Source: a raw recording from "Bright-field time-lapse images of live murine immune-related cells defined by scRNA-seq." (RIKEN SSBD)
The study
Single live mouse cells were filmed without labels, then isolated by an automated cell picker and profiled by single-cell RNA sequencing, which gave each cell its type. One set covers three cell lines (T cell, leukemia, hematopoietic progenitor); another covers primary blood CD4+ T, CD8+ T and B cells. The collection pairs each cell's bright-field movie with its sequencing-defined type.

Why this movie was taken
It is one recording of many, not chosen for any event. It is centred on one cell assigned to the T cell line; the lines were apparently imaged as a mixture (inferred from the file name). No treatment or control is recorded; medium, temperature and substrate are unknown. Greyscale transmitted light, one focal plane, Nikon Ti2-E, 20x objective; brightness is optical contrast and depends on focus, not a reporter. 30 frames, 1 min apart, 0 to 29 min. The field is a 32 x 32 µm crop, enlarged 4x to 0.08 µm per pixel, with fixed contrast; no frames dropped or averaged. The crop appears re-centred on the cell in each frame, so travel across the dish cannot be read.

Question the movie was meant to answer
What do the outline, size and internal texture of this cell look like over 29 min, and do they change?

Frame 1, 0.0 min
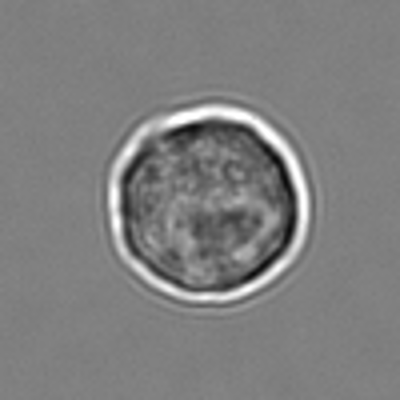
The subject is a single live mouse cell of a T cell line, assigned by the sequencing done after filming. A cultured T cell line normally grows in suspension and divides repeatedly. Its large nucleus leaves limited cytoplasm for mitochondria, vesicles and ribosomes, and the actin-myosin cortex beneath the membrane holds the cell round against its internal pressure. Cortex remodelling can produce ruffles, blebs or a polarised, crawling shape, and organelles are moved along microtubules. With no stimulus recorded, the movie probes baseline behaviour: whether shape, size and interior stay steady over half an hour.

The cell now looks rounded and unpolarised, with no uropod, broad lamellipod or large bleb. It is about 14 µm across, larger than a typical resting blood T cell and plausible for a growing, cycling line. Its edge is continuous but gently faceted, and the rim weakens at one short stretch, perhaps a small local protrusion or ruffle, or membrane tilted out of focus. The interior is finely granular, fitting a cytoplasm full of organelles, with no sign of swelling or fragmentation. An irregular darker patch, partly bordered by lighter material, may be nuclear content such as nucleoli or chromatin. Without a DNA label, neither the nuclear boundary nor the cell-cycle stage can be assigned.

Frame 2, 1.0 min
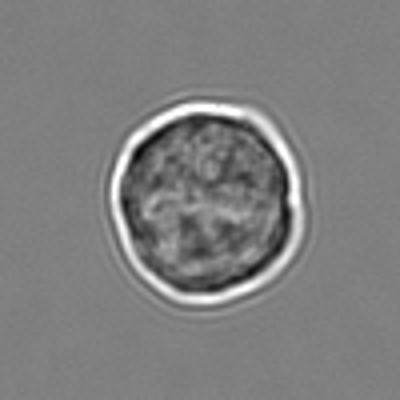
The cell is remodelling its surface on a scale of a minute or less while its overall size and rounded form hold. The weak stretch of rim seen at the start is now continuous, so it was transient: a small ruffle or fold that settled, or membrane that tilted back into focus. On another side, a shallow notch now separates two gently curved segments of edge. Local differences in cortical actin-myosin tension or membrane attachment could produce this. In rounded fibroblasts held in suspension, the cell shape fluctuates irregularly over minutes and blocking myosin II stops the contractions (PMC4275901); whether the same motor acts here is not shown. No bleb or leading edge has formed.

The interior has rearranged too. The darker region stays in the same half of the cell but now appears as several separate patches, and few granules can be matched between frames. Organelle movement probably contributes, but a loosely attached cell may also roll or shift in depth, bringing different material into focus. The break-up of the dark region is therefore not evidence of chromatin condensation or nuclear fragmentation.

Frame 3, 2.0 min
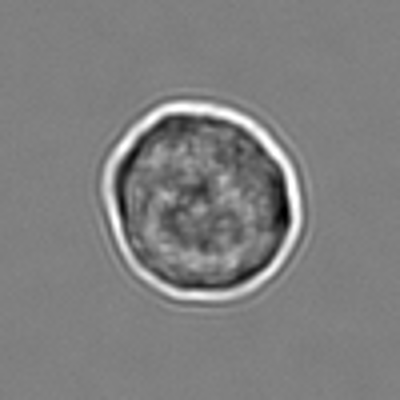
The cell keeps reshaping its cortex without committing to a front or back. The shallow notch of a minute ago has smoothed out, and the edge there is now a blunt corner. Other facets have also shifted around the outline while the cell's width stays about the same. Short-lived local differences in cortical tension, evened out as actin turns over, would explain this, although rotation of a slightly faceted cell could contribute. Just inside the former notch lies a darker, granule-poor patch. It may be a pocket of organelle-free peripheral cytoplasm, or simply a steeper cell edge bending the light.

The dark interior patches now form a loose, rounded group about 6-7 µm across, partly ringed by lighter granular material. This arrangement fits nuclear content surrounded by organelles somewhat better than the scattered patches did, but the region is small for a whole nucleus in this cell and has no clear envelope. Its rearrangement within a minute still suggests rolling or a focus shift as well as organelle movement.

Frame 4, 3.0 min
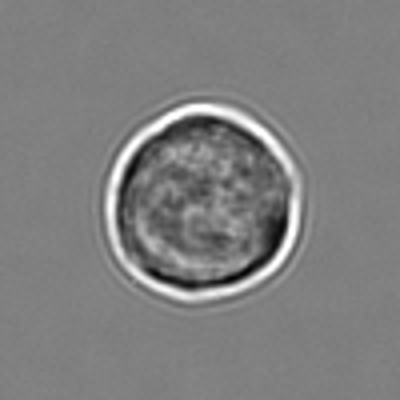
The cell is still adjusting its cortex locally while keeping its size and rounded, unpolarised form. The blunt corner of a minute ago has eased into a smoother curve, and a slight outward bump with a weakened rim now sits on the same flank. This resembles the weak stretch at the start, so it is probably another small ruffle or fold, or membrane tilting out of focus. It is too slight to call a bleb. The edge changes do not follow one shared direction, which favours local reshaping over simple in-plane rotation, though out-of-plane rolling remains possible. The granule-poor peripheral patch persists and is slightly broader, so it was not a one-frame flicker, but a steep edge could still produce it.

Inside, a smooth lighter band now borders much of the darker region, which spans roughly 9 µm. That size and curved border fit a lymphocyte nucleus ringed by organelles better than the earlier patches did. The apparent growth since 2 min is probably a change in the plane seen, not nuclear swelling.

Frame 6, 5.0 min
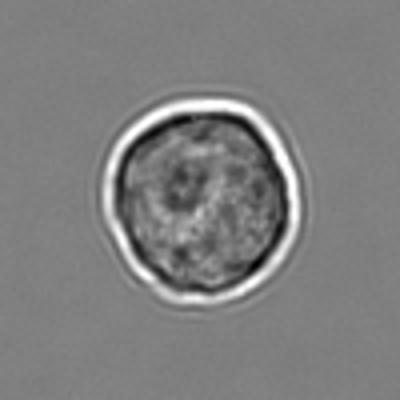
The cell's cortex is still reshaping locally, with no lasting front or rear. The bump with a weakened rim seen at 3 min settled over two minutes, passing through a blunt corner into a nearly straight edge. Meanwhile, a small indentation and shallow bulge formed on another flank, and the cell lengthened by up to 1 µm along one axis. Uneven cortical tension or a small membrane fold would explain this; the bulge is too slight to call a bleb. The granule-poor peripheral patch was gone by 4 min, when a similar one briefly appeared on the opposite flank, so these are short-lived pockets or steep stretches of edge, not a fixed cell structure.

The interior has turned over again in two steps. At 4 min a rounded dark body about 5 µm across, with one very dark spot and light borders on two sides, lay within the half that held the broad dark region. By 5 min a compact, lighter-centred cluster about 4 µm across lies nearly 3 µm away on the other side of the midline, and almost nothing else in the interior can be matched between these two minutes. One body carried round as the cell rolled would fit, as would two different structures seen in turn after a focus shift. It could be nucleolar or chromatin material, or grouped organelles. The 9 µm nuclear outline suggested at 3 min is now less secure.

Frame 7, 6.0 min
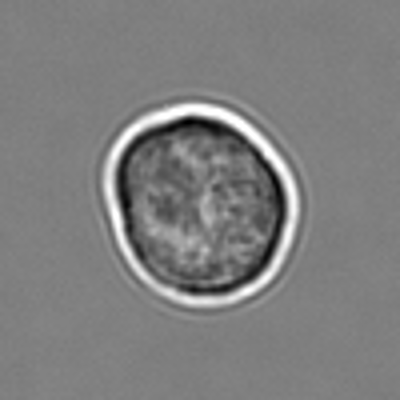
The cell has become slightly oval, narrowing by about 1.2 µm along one axis while the axis across it lengthens by a fraction of a micrometre, so it is now about 12% longer than wide. An even cortical contraction would shrink the whole outline, so uneven cortical tension redistributing the contents is more likely, although a tumbling, non-spherical cell could look similar. The indentation and shallow bulge seen at 5 min have smoothed into a continuous curve. On the opposite side, one flank has flattened beside a new blunt corner. The cell has no ruffling front or narrow tail, so this is not yet migratory polarity.

Inside, the compact cluster has loosened, but the coarse layout is carried over: a dark area remains in the same half of the cell, partly bordered by lighter granular material, perhaps turned slightly. Beside it lies a smooth, lens-shaped light body about 3 µm long, which could be a nuclear fold or indentation, or a vesicle. A dark area that outlasts its own sharp outline suggests a compartment going in and out of the focal plane rather than condensed chromatin coming apart.

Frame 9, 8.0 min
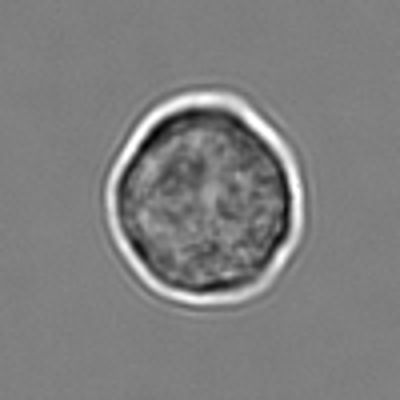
The cortex has let one end of the cell push out into a low, broad cap on top of an elongation the cell has kept for several minutes. At 7 min this end was only a blunt corner on a cell still about 10% longer than wide, its long axis turned by some 15° from 6 min, with a shallow dent on one flank. By 8 min the corner had widened into a cap about 5-6 µm across at one end of that axis, set off on one side by a concave shoulder, and the dent had smoothed out. A thin, granule-poor band lies beneath the cap. Cytoplasm pressed against a locally weaker cortex, or modest actin-driven spreading, could produce this. It is too shallow to call a bleb or a leading edge. The cell also has a second slight indentation near the opposite end, so the unevenness is not confined to one pole.

The granules have rearranged, but a dark area persists in the same half and a lighter patch stays near the centre, though it has become more diffuse. The coarse interior matches well from each minute to the next, which argues against a large roll over these two minutes and makes a passing vesicle less likely; a nuclear fold remains possible.

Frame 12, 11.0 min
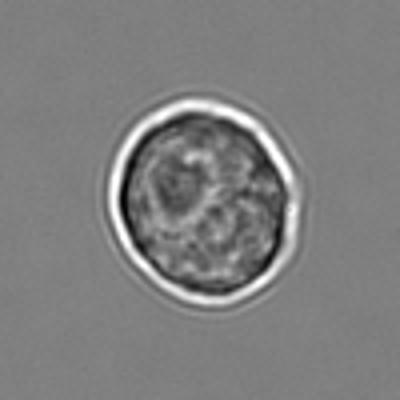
The cell stays drawn out along one axis for several minutes while the small features on its edge come and go. By 9 min the cap's shoulders had gone, but that end was not pulled in: the cell was a smooth oval about 14% longer than wide, its most elongated form so far. It rounded up at 10 min, with a blunt point on one flank. By 11 min it is again about 14% longer than wide, along an axis within about 30° of the one held from 6 to 9 min, with a slight dent and weakened rim near that point. A cortex that stays slightly tenser around the cell's waist could give a repeating axis; a slightly ellipsoidal cell resting in one orientation would look the same. Neither end has become a leading edge.

Inside, a dark area has stayed in the same half since 5 min and is now better defined, ending as a rounded body about 4-5 µm across, bordered by a lighter band with a bright arc on one side. Its persistence argues for a real compartment and against a full roll. It may be a nuclear lobe or section, or a large nucleolus; its sharper border probably reflects focus. The light patch near the centre, earlier read as a possible nuclear fold, may instead have been part of this border.

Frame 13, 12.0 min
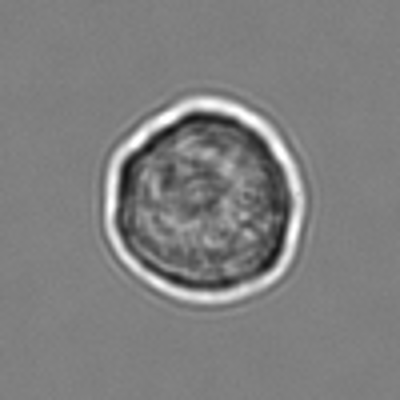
The cell has traded its slanted oval for a blunt, many-sided outline. Its narrow axis widened by about 1.2 µm while the long one barely changed, so the projected area rose by about 6%. The rim also thickened, so part of this gain is probably a focus or tilt change and not new volume. The flank beside the former dark body has flattened and dipped slightly between two blunt corners, while the weak rim and dent on the opposite flank have become a continuous, gently pointed edge. Several facets changing together within a minute suggest uneven cortical tension around the whole cell rather than one protrusive front, and there is still no bleb or polarity. Tumbling could contribute.

The rounded body of 11 min has lost its border and bright arc, leaving looser dark patches nearer the centre. The whole interior now looks finer, with faint concentric arcs and a broader dark edge, so a change in the cell's depth or tilt probably explains this better than nuclear breakdown. The compartment may well persist out of focus, but its sharp outline was not stable enough to define a nucleus or large nucleolus.

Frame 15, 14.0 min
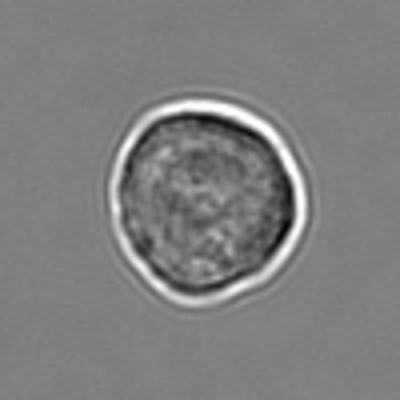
The cell keeps redistributing cortical tension around an almost constant outline, still without a front or rear. The flank that dipped at 12 min stayed slightly indented at 13 min, while the rim opposite weakened at a small notch. By 14 min both had smoothed, and a new shallow concavity had formed between two blunt convex stretches elsewhere. Dents that form and fill within a minute or two fit local contraction and relaxation of actin-myosin, though tilting could contribute.

Inside, a smooth, granule-poor oval about 6 by 4 µm came into view at 13 min, edged by lighter granular material, then faded to a vaguer dark area in the same half. It may be part of the nucleus passing through focus, with organelles crowded around it. Light granules remain near the opposite edge at 14 min, but the rest of the interior matches no better than chance between these two minutes. A roll or a sizeable depth change can therefore not be excluded, and the dark areas at 13 and 14 min need not be the same structure.

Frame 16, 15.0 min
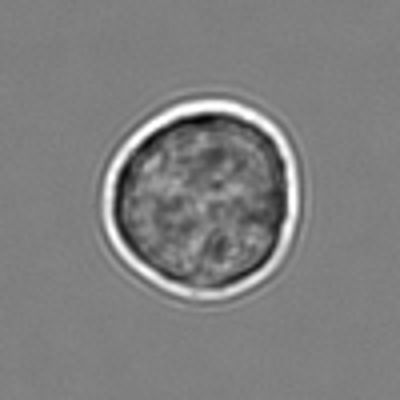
The cell has relaxed its most recent dent and returned to a rounder outline, again without forming a front or rear. The concavity present at 14 min has filled into a smooth convex curve, while the neighbouring flank, which bulged outward, has flattened and carries only a faint nick. A local cortical contraction letting go, with cytoplasm pushed back into the slack stretch, would explain this; a small tilt could contribute. Overall size is nearly unchanged, so there is no sign of swelling or volume loss.

The interior is now more coarsely patterned: the vague oval has given way to several separate dark patches, including one about 2 µm long partly ringed by lighter material near the filled dent. These could be chromatin or nucleoli, or gaps between organelles. One light granular streak keeps roughly its place beneath the edge, which argues against a large roll. Organelle movement plus a slight depth change is therefore more likely, and the scattered patches are not evidence of nuclear fragmentation.

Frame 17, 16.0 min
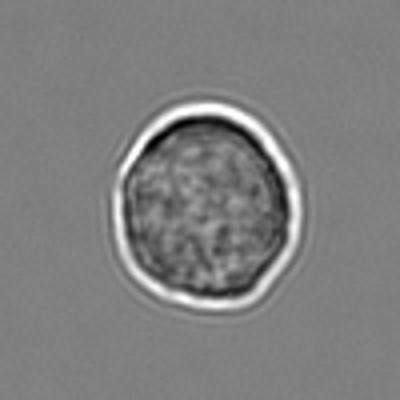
The cell has pushed one end out into a low, broad cap while narrowing by about 0.8 µm across and lengthening by about as much, so it is now a blunt oval of nearly the same projected area. The cap is about 6-7 µm wide, set between two shallow concave shoulders, and includes the stretch that carried the faint nick at 15 min. A locally slack or weak cortex there, with tension elsewhere pressing cytoplasm toward it, would explain the shape; modest actin-driven spreading or a small tilt could contribute. It resembles the cap of 8 min but sits at the opposite end of nearly the same axis, the one the cell has favoured since 6 min. Bulging at either end of a preferred axis is not polarity, and the cap is too shallow to call a bleb. A new weak-rimmed corner on a distant flank adds to the unevenness.

The interior looks finer again, and the light streak beneath the edge can no longer be identified. Two small dark spots lie near where the light-ringed patch was, perhaps its remains. The dark edge has also thickened at the end opposite the cap, so a tilt or depth change probably accompanies organelle movement.

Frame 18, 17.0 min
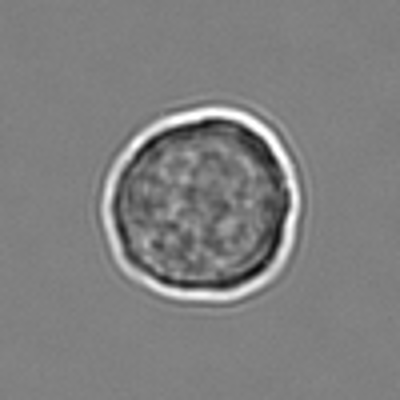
The cell has drawn its cap back in and returned to a nearly round form, shortening along its long axis by about 1 µm while widening by roughly 0.8 µm across it. The projected area hardly changes, so cytoplasm flowing back as cortical tension evened out would explain this with little volume change. The cap was gone within a minute, so it was a passing bulge and not the start of a leading edge. Unevenness continues elsewhere: one flank now has a small notch with a weakened rim beside a slight bulge, probably a fold or ruffle, and there is still no front or rear.

Beneath the flank next to that notch, a darker, granule-poor band separates the edge from a curved light border. It could be peripheral cytoplasm around the granular interior, or a steeper stretch of edge. The two small dark spots can no longer be followed, and a smooth light patch about 2 µm across lies in the same half. Faint arcs along the nearby edge and a more even dark rim suggest that a tilt or depth change accompanies organelle movement.

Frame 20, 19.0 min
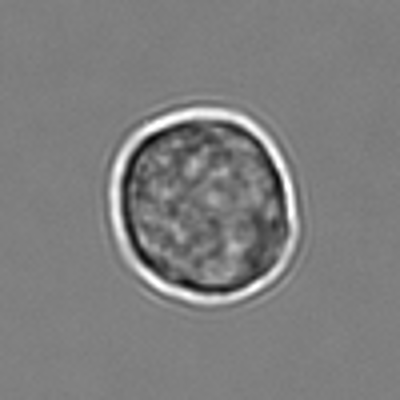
The cell is letting one flank push outward into a low, broad bulge while narrowing by about 1 µm across that direction; it lengthens by less than 0.5 µm along it. The bulge grows beside the notch seen at 17 min: by 18 min the flank there is a blunt corner below a concave shoulder, and by 19 min it is a rounded cap. Beneath it lies a darker, granule-poor pocket about 4-5 µm long, and its rim is thinner than elsewhere. Fluid cytoplasm pressed into a locally weak cortex, ahead of the larger organelles, would explain this. It is the most bleb-like shape so far but too shallow to call a bleb, and a tilted edge could also thin the rim.

At 18 min a smooth region roughly 9 µm wide appeared, bordered by a light arc and holding dark spots of 1-2 µm. It could be the nucleus with nucleoli, which partly restores the 3 min reading. By 19 min coarse granules obscure it, so focus or tilt probably changed again.

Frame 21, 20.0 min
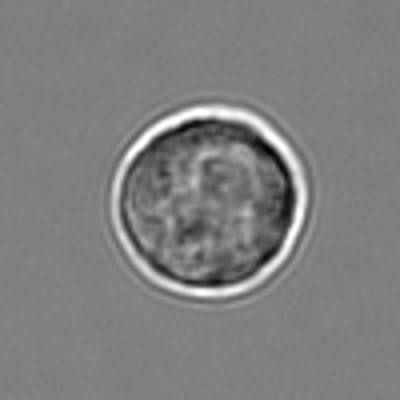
The cell has taken its bulge back in and become nearly round, shortening by about 1 µm along the bulge's own axis and widening by about as much along another. The projected area hardly changes, so the cortex there has probably regained tension and pushed cytoplasm back, with little volume change. The thin rim over the bulge is now as strong as elsewhere, and the concave shoulder has filled, so this was a third passing bulge, not a leading edge or the start of a bleb. Only slight facets remain on that side.

The granule-poor pocket has given way to a broader dark crescent along the same side, perhaps the same fluid cytoplasm spread out, or a steeper edge after a tilt. Deeper in, a light arch encloses a smoother region about 5 µm wide. It could be a nuclear lobe with organelles packed around it, but it is narrower than the 18 min outline, so the two may be different optical sections. A separate dark patch of about 2-3 µm cannot be assigned to a nucleolus or to chromatin.

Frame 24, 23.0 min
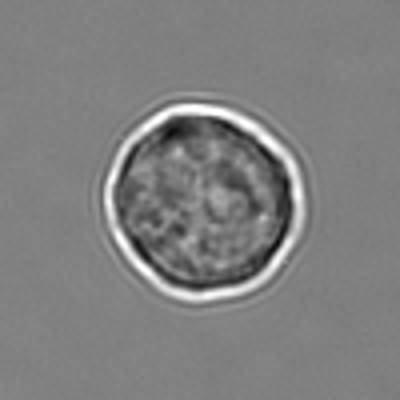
The cell has gone through another round of cortical deformation and recovery, with two regions giving way together. By 21 min one flank bulged between two shallow dents, and the larger dent set off a second, broad cap on the neighbouring end. Tightening of actin-myosin at the dents, with cytoplasm pressed into the slacker stretches between, would explain this. By 22 min the dents had largely filled. The rim was then at its faintest, thin all round and weakest over the bulged flank, and the projected area was about 4% smaller. By 23 min the rim is strong again, the area has risen by over 6% and the outline is many-sided and nearly round. A focus change explains this dip and return in apparent size better than water leaving and re-entering the cell within two minutes. No front or rear has formed.

The broad dark crescent broke into patches by 22 min. Now a granule-poor pocket about 2-3 µm long lies under one blunt corner, perhaps fluid cytoplasm or a steep edge. Deeper in, a smooth, light body about 3-4 µm across, bordered on one side by a dark arc, has come into view. It could be a vacuole or part of the nucleus; its sudden appearance favours a focus or tilt change over new assembly.

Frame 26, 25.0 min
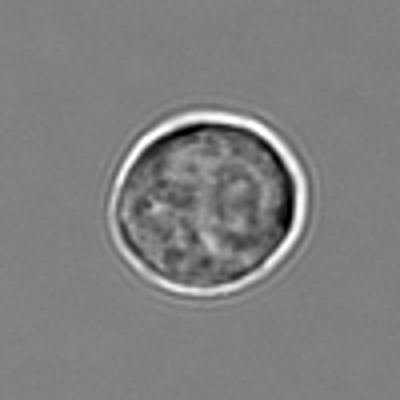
The cell has pulled its cortex through another brief deformation and settled into its smoothest oval outline for several minutes. At 24 min one flank flattened and dipped between two blunt corners, while a shallow concavity formed on the opposite side beside a weak-rimmed bulge. By 25 min both had filled. Actin-myosin tension rising locally and then evening out would explain this. The outline is also smaller in nearly every direction than at 24 min, by up to 1.3 µm, with about 7% less projected area, while only the long axis holds. The rim is thin overall and the dark inner edge is thick on one side and thin on the other, so a tilt or focus change probably accounts for much of the loss; it is not good evidence of shrinkage.

Inside, the dark arc of 23 min stays in the same half, hook-shaped at 24 min and now an oval ring about 4 by 5-6 µm around a lighter, mottled centre. This persistence favours a real compartment and argues against a full roll. The mottled centre fits a nuclear lobe or grouped organelles better than the vacuole suggested earlier, but neither can be confirmed without a label.

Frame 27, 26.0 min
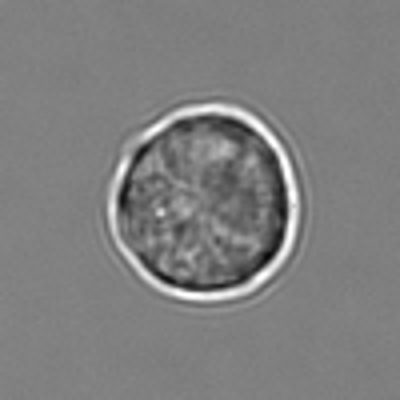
The cell has rounded up from its smooth oval under uneven cortical tension, narrowing by about 0.5-0.8 µm along the former long axis while lengthening by about 1.1 µm across it into a nearly round, faceted shape. Opposite changes on the two axes fit contents being redistributed, but the projected area rises by about 5%, recovering most of what was lost at 25 min, so a tilt back or tumbling probably contributes. One flank has flattened into a shallow dent with a weakened rim at its end, probably local actin-myosin contraction or a small fold. No bleb or front has formed.

The oval ring of 25 min has opened into a looser dark area in the same half, still bordered on its outer side by light granules. The compartment probably persists in a different optical section, but its ring shape was not stable enough to identify a nuclear lobe. In the opposite half, a compact bright spot about 0.6 µm across lies within about 1 µm of the earlier light patch. It may be a refractile granule or lipid droplet coming into focus. Its position argues against a large roll, and the more even dark inner edge suggests a small tilt or depth change.

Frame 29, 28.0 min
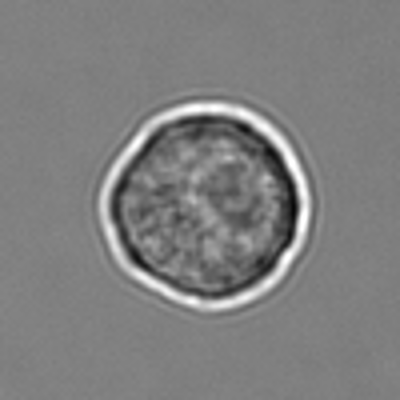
The cell has deformed and recovered again, but this time its outline also looks larger. At 27 min one flank straightened between a blunt corner and a tapered end with a thin rim, as if cortical tension had pressed cytoplasm into both. By 28 min these had rounded off, leaving a small nick and shallow dents. No front or bleb has formed.

Between 27 and 28 min the cell widened by an average of about 0.9 µm, and up to 1.5 µm in one direction, and its projected area rose by about 12%, unlike the earlier opposite changes on two axes. Its rim thickened too, from about 0.63 to 0.73 µm, and in this movie the apparent size has risen and fallen with rim thickness, so a focus change probably explains much of the gain; slight flattening or swelling cannot be excluded.

The dark area stays in the same half, lined by a bright arc at 27 min and now a mottled patch about 5 µm across with a lighter border. This supports a lasting compartment, perhaps a nuclear lobe. The bright spot is gone, probably out of focus.

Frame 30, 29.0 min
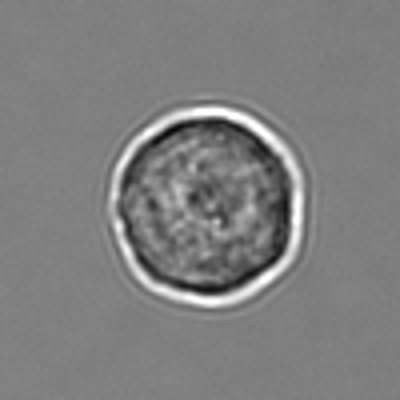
The cell has lost the extra width it showed at 28 min, narrowing by about 1.2 µm along one axis and 0.6 µm along the other. Because the apparent gain reversed within a minute, a focus or tilt change explains it better than swelling followed by volume loss. The cortex is still adjusting locally: the small nick has smoothed into a blunt corner, while a new one with a weakened rim sits on the opposite flank, probably a fold or brief contraction.

The 5 µm mottled patch has lost its border, leaving dark spots under 1 µm and a small bright granule near the centre. A different optical section plus organelle movement could do this, so a nuclear lobe remains unproven.

Over 29 min the cell stays intact and roughly rounded, reshaping its edge within minutes without a lasting front, sustained bleb or division. That fits a live, unpolarised T cell line with a dynamic cortex, though tumbling may contribute.

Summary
A T cell line normally grows in suspension, and its actin-myosin cortex holds the cell round against internal pressure. Local changes in cortical tension or membrane attachment can dent or bulge the surface, and cytoplasm flows to match. This cell, about 14 µm across, behaved that way throughout. It was rounded and faceted at 0 min, oval from 6 to 9 min and again at 11 and 16 min, nearly round at 10, 17 and 20 min, and many-sided at 29 min. It was never more than about 15% longer than wide. Low, broad caps formed at 8, 16, 19 and 21 min and were largely taken back within one or two minutes. Notches and weak-rimmed corners came and went on different flanks, and most were unrecognisable a minute later. The cell never made a lasting front, uropod or sustained bleb, and it did not divide or break up.

The granular interior rearranged almost every minute. A darker area nevertheless stayed in one half from 5 to 11 min, and another from 23 to 28 min, while their borders kept changing. Between other minutes (4–5, 13–14, 28–29 min) the interior could not be matched at all. Organelle movement probably combined with tilts, rolls or focus shifts. Cortical tension is inferred, since neither actin nor myosin was labelled. In suspended, rounded fibroblasts, similar minute-scale shape fluctuations stop when myosin II is blocked (PMC4275901).

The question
The movie answers the question partly. It is clear for the outline: the cell stays rounded, but its edge changes within a minute or two, and a mild elongation can last several minutes. Size shows no change that can be trusted. The apparent diameter was about 0.4 µm (under 3%) smaller from 17 to 27 min than before and rose again at 28 min, but it followed the thickness of the bright rim, as a focus change would make it do, and one plane cannot measure volume. Texture stays granular and its pattern changes repeatedly, but focus, tilt and organelle movement cannot be separated. The nucleus and cell-cycle stage remain unassigned. One cell also cannot show what is typical: of two other cells of this line in the collection, one stayed rounded with a thin rim and movable dark and bright granules, and the other was deeply lobed.

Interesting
1. The cell made repeated shallow caps, some over granule-poor cytoplasm (8 and 19 min). These may be weak, quickly retracted bleb-like bulges where the cortex slackens. I am moderately sure the bulges are real and unsure of the cause. Film labelled actin and membrane every few seconds in 3D, with and without a myosin inhibitor.

2. The darker area held its place from 5 to 11 min, well beyond chance, while its border appeared and vanished. It may be a nucleus or nuclear lobe seen in changing sections; the area seen from 23 to 28 min lies on another side and may or may not be the same structure. Confidence is moderate that a compartment persisted for those minutes and low that it is nuclear. A live DNA dye with z-stacks would test it.

3. From 6 to 16 min the cell elongated several times along nearly the same axis, with caps at either end of it (8 and 16 min), and this preference was lost afterwards. When the cap of 16 min formed and was withdrawn, narrowing on one axis matched lengthening on the other with almost no change in projected area. A lasting unevenness in the cortex could set the axis, but so could a slightly ellipsoidal cell resting in one orientation. Confidence is low. Compare 3D shape in free cells and in cells held gently in microwells, with surface beads to report rotation.

